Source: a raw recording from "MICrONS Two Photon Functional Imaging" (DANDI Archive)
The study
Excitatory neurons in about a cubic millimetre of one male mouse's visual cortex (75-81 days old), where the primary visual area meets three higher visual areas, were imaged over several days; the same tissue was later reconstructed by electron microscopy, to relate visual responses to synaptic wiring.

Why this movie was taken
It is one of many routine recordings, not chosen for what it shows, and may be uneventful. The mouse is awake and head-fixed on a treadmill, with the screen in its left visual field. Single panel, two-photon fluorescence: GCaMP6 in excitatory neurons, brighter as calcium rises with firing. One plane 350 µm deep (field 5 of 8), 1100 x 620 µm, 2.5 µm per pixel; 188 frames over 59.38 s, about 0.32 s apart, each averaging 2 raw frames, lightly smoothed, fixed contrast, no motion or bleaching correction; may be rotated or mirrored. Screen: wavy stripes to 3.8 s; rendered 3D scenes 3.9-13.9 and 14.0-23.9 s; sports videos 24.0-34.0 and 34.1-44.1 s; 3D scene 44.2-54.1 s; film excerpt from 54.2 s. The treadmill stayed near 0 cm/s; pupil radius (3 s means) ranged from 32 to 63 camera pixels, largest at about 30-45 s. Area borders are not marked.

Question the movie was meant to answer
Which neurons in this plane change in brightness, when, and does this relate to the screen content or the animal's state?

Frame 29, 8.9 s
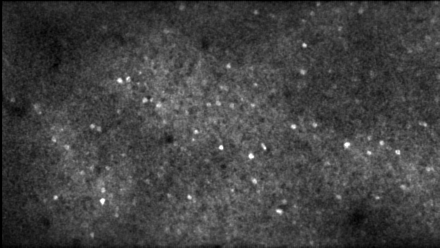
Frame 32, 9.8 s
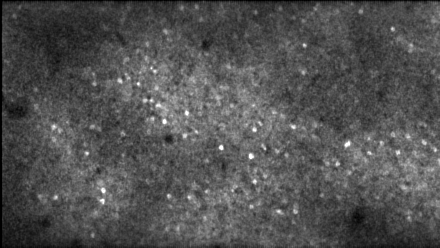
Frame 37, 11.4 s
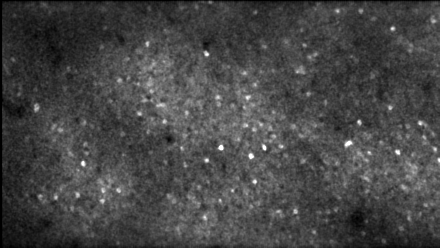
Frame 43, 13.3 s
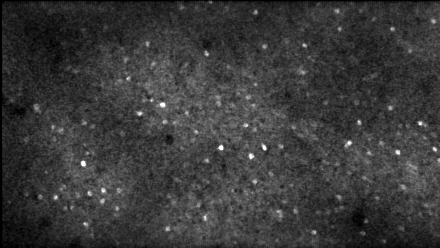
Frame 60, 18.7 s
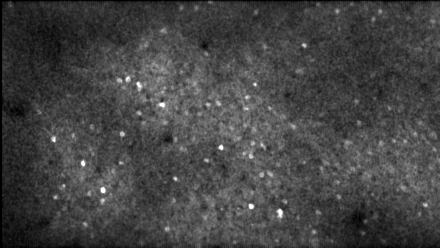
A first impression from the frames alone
The shared neuropil signal crests about 6 s into four of the five complete clips, giving crests at multiples of about 10 s. Seen and described in the notes: plane-wide haze crests near 10.2, 20-21, 40.6 and 50.2 s, each about 6-6.5 s after its clip began. The first sports clip is the exception, with rises near 24.8 and 33.3 s. The notes treat each crest as a separate mid-clip event. Inference: this could be a slow build-up and adaptation to each clip, or an internal rhythm near 0.1 Hz. Known: arterioles show vasomotion near 0.1 Hz and cortical excitability has infraslow fluctuations, and blood volume can alter the fluorescence collected. The clips also last about 10 s, so clip locking and an internal rhythm are confounded here, and the cycles are few.

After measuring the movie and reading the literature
Apparent ten-second brain rhythm is probably coincidence
Background brightness in a mouse's visual cortex peaked about six seconds into four of five ten-second video clips in this recording, but into only one of 18 clips in four other recordings, so irregular plane-wide brightness changes most likely lined up by chance.

Two tests that the cause needs could not be run: there is no calcium-insensitive channel, and the clips' own content was unavailable. The vessel measure proved insensitive, since even planted 10% diameter changes barely registered. I therefore judge the timing firmly and the cause only loosely.

The haze does rise and fall together across the plane (r = 0.82-0.97). The first reader's times are right: in 4 of 5 clips the largest peak falls 6.0-7.0 s after clip onset. Rises of 22-57% over the preceding trough are large, in-plane shift is at most 0.3 pixel, and display gamma makes no difference.

The regularity is weaker. The trace has twelve clear peaks; two of the four clips have a rival peak nearly as high, and most of the average bump comes from the first two scenes. Clip time courses barely resemble each other (mean r = 0.11). Autocorrelation at 10 s is 0.05, and power near 0.1 Hz does not exceed red noise (p = 0.21). The bump within this movie gives p = 0.012 or 0.037 by two nulls, which speaks for it, but its latency was chosen after looking.

Repetition is the stronger test. In four other movies of the same mouse, 1 of 18 clips peaks at 5.5-7.5 s, and the pooled excess is -0.006 (p = 0.59). One movie leans towards the claim (+0.055, p = 0.07). The same measurement finds a planted 15% bump in 97% of trials. A crest common to clips in general is therefore unlikely. None of six movies has a significant 0.1 Hz peak, but a rhythm of 5% amplitude would usually be missed. Similar fluctuations occur in noise blocks.

Evidence on cause is mixed. Cell signal follows the haze at r = 0.72, but at only 0.27 after dividing by local background. Of 306 cells, more rise than fall by 2 z at 10.2 s (29 against 16), 20.5 s (23 against 5) and weakly 40.6 s (10 against 6), but fewer at 50.2 s (7 against 20). Vessel profiles brighten with the tissue, so out-of-focus haze or a multiplicative change contributes; uneven rises argue against gain alone. Published two-photon blood-occlusion effects are near 1%. Pupil does not explain the crests (r = 0.02).

My inference is irregular, shared calcium activity that aligned with four of five clips by chance. Shared neuropil fluctuations are known (PMC5519560). The source passages I read do not report clip-aligned neuropil.

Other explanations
Timing rivals:
(1) Build-up and adaptation locked to every clip, about 3%: 1 of 18 other clips peaks in the window, pooled excess -0.006, with power for 15% bumps.
(2) Internal rhythm near 0.1 Hz, about 7%: 0 of 6 movies (this one included) has a significant peak; autocorrelation at 10 s is 0.05; best phase differs by movie (which alone would not refute a free-running rhythm). Planted amplitude 0.10 was found in 71% of trials, 0.05 in 20%, so a weak rhythm remains open.
(3) Events at similar times in these particular clips, about 5%: not testable; clip pixels are unavailable.
Cause rivals (separate question):
(4) Vasomotion or blood volume: my vessel test does not count. Dark-profile area gave r = -0.08 to 0.11, but planted +-10% diameter changes gave only 0.13-0.35. Size argues against it as the main cause: about 1% dF/F at locomotion onset in PMC12119086, against 20-57% here; that paper's cases differ.
(5) Gain, light collection or focus: vessel profiles brighten like the tissue (16-61%), which fits haze or a multiplicative change. Rises differ across blocks (47-71% at 10.2 s, 16-30% at 40.6 s, 5th-95th percentile) and maps differ between crests, which is against pure gain; block noise and axial motion were not measured.
(6) Pupil-linked arousal: r = 0.02 here, -0.46 to 0.25 elsewhere, 3 s bins; no support for these crests, but bins are coarse.

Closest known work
Nearest: PMC5519560 (opened in passages): two-photon neuropil in mouse V1; stimulus-independent changes coherent to at least 200 µm, and visual responses more reliable than somatic ones. Same: shared neuropil signal. Differs: gratings of about 0.5 s, 200-250 µm fields, 0.05 Hz high-pass, no clip phase. What is left as new: nothing supported; the wider spread across this field is an extension in scale of a known signal.
PMC4922613 (opened in passages): global stimulus-independent fluctuations in awake mouse visual cortex, correlated with pupil; haemodynamic, and pupil did not match here.
PMC12119086 (opened in passages): haemodynamic occlusion in two-photon imaging, about 1% at locomotion onset.
PMC6284571 (opened in passages): global waves of spontaneous GCaMP activity in mouse neocortex; widefield, no clips.
PMC11023696 (abstract only): vasomotion entrained by 0.25 Hz stimuli.
PMC8397750 (abstract only): sparse episodic V1 cell responses to repeated movies.

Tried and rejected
Clip-locked averages with phase-randomised and circular-shift nulls; peak clustering; leave-one-clip-out; AR(1) spectrum; autocorrelation; 10.06 s phase; planted bumps and rhythms; pupil; shift and fine structure; crest-to-trough maps (map correlations -0.37 to 0.33); overlap of the 30 most active cells between crests (mostly 0-5, near the 2.9 of 306 expected by chance; 11 for 50.2 and 52.8 s); background-normalised cells. Rejected as insensitive: vessel area. Dropped from the first draft: that cells brighten at every crest. Not tested: screen luminance and cuts, eye movements, fine pupil, axial motion, other fields.

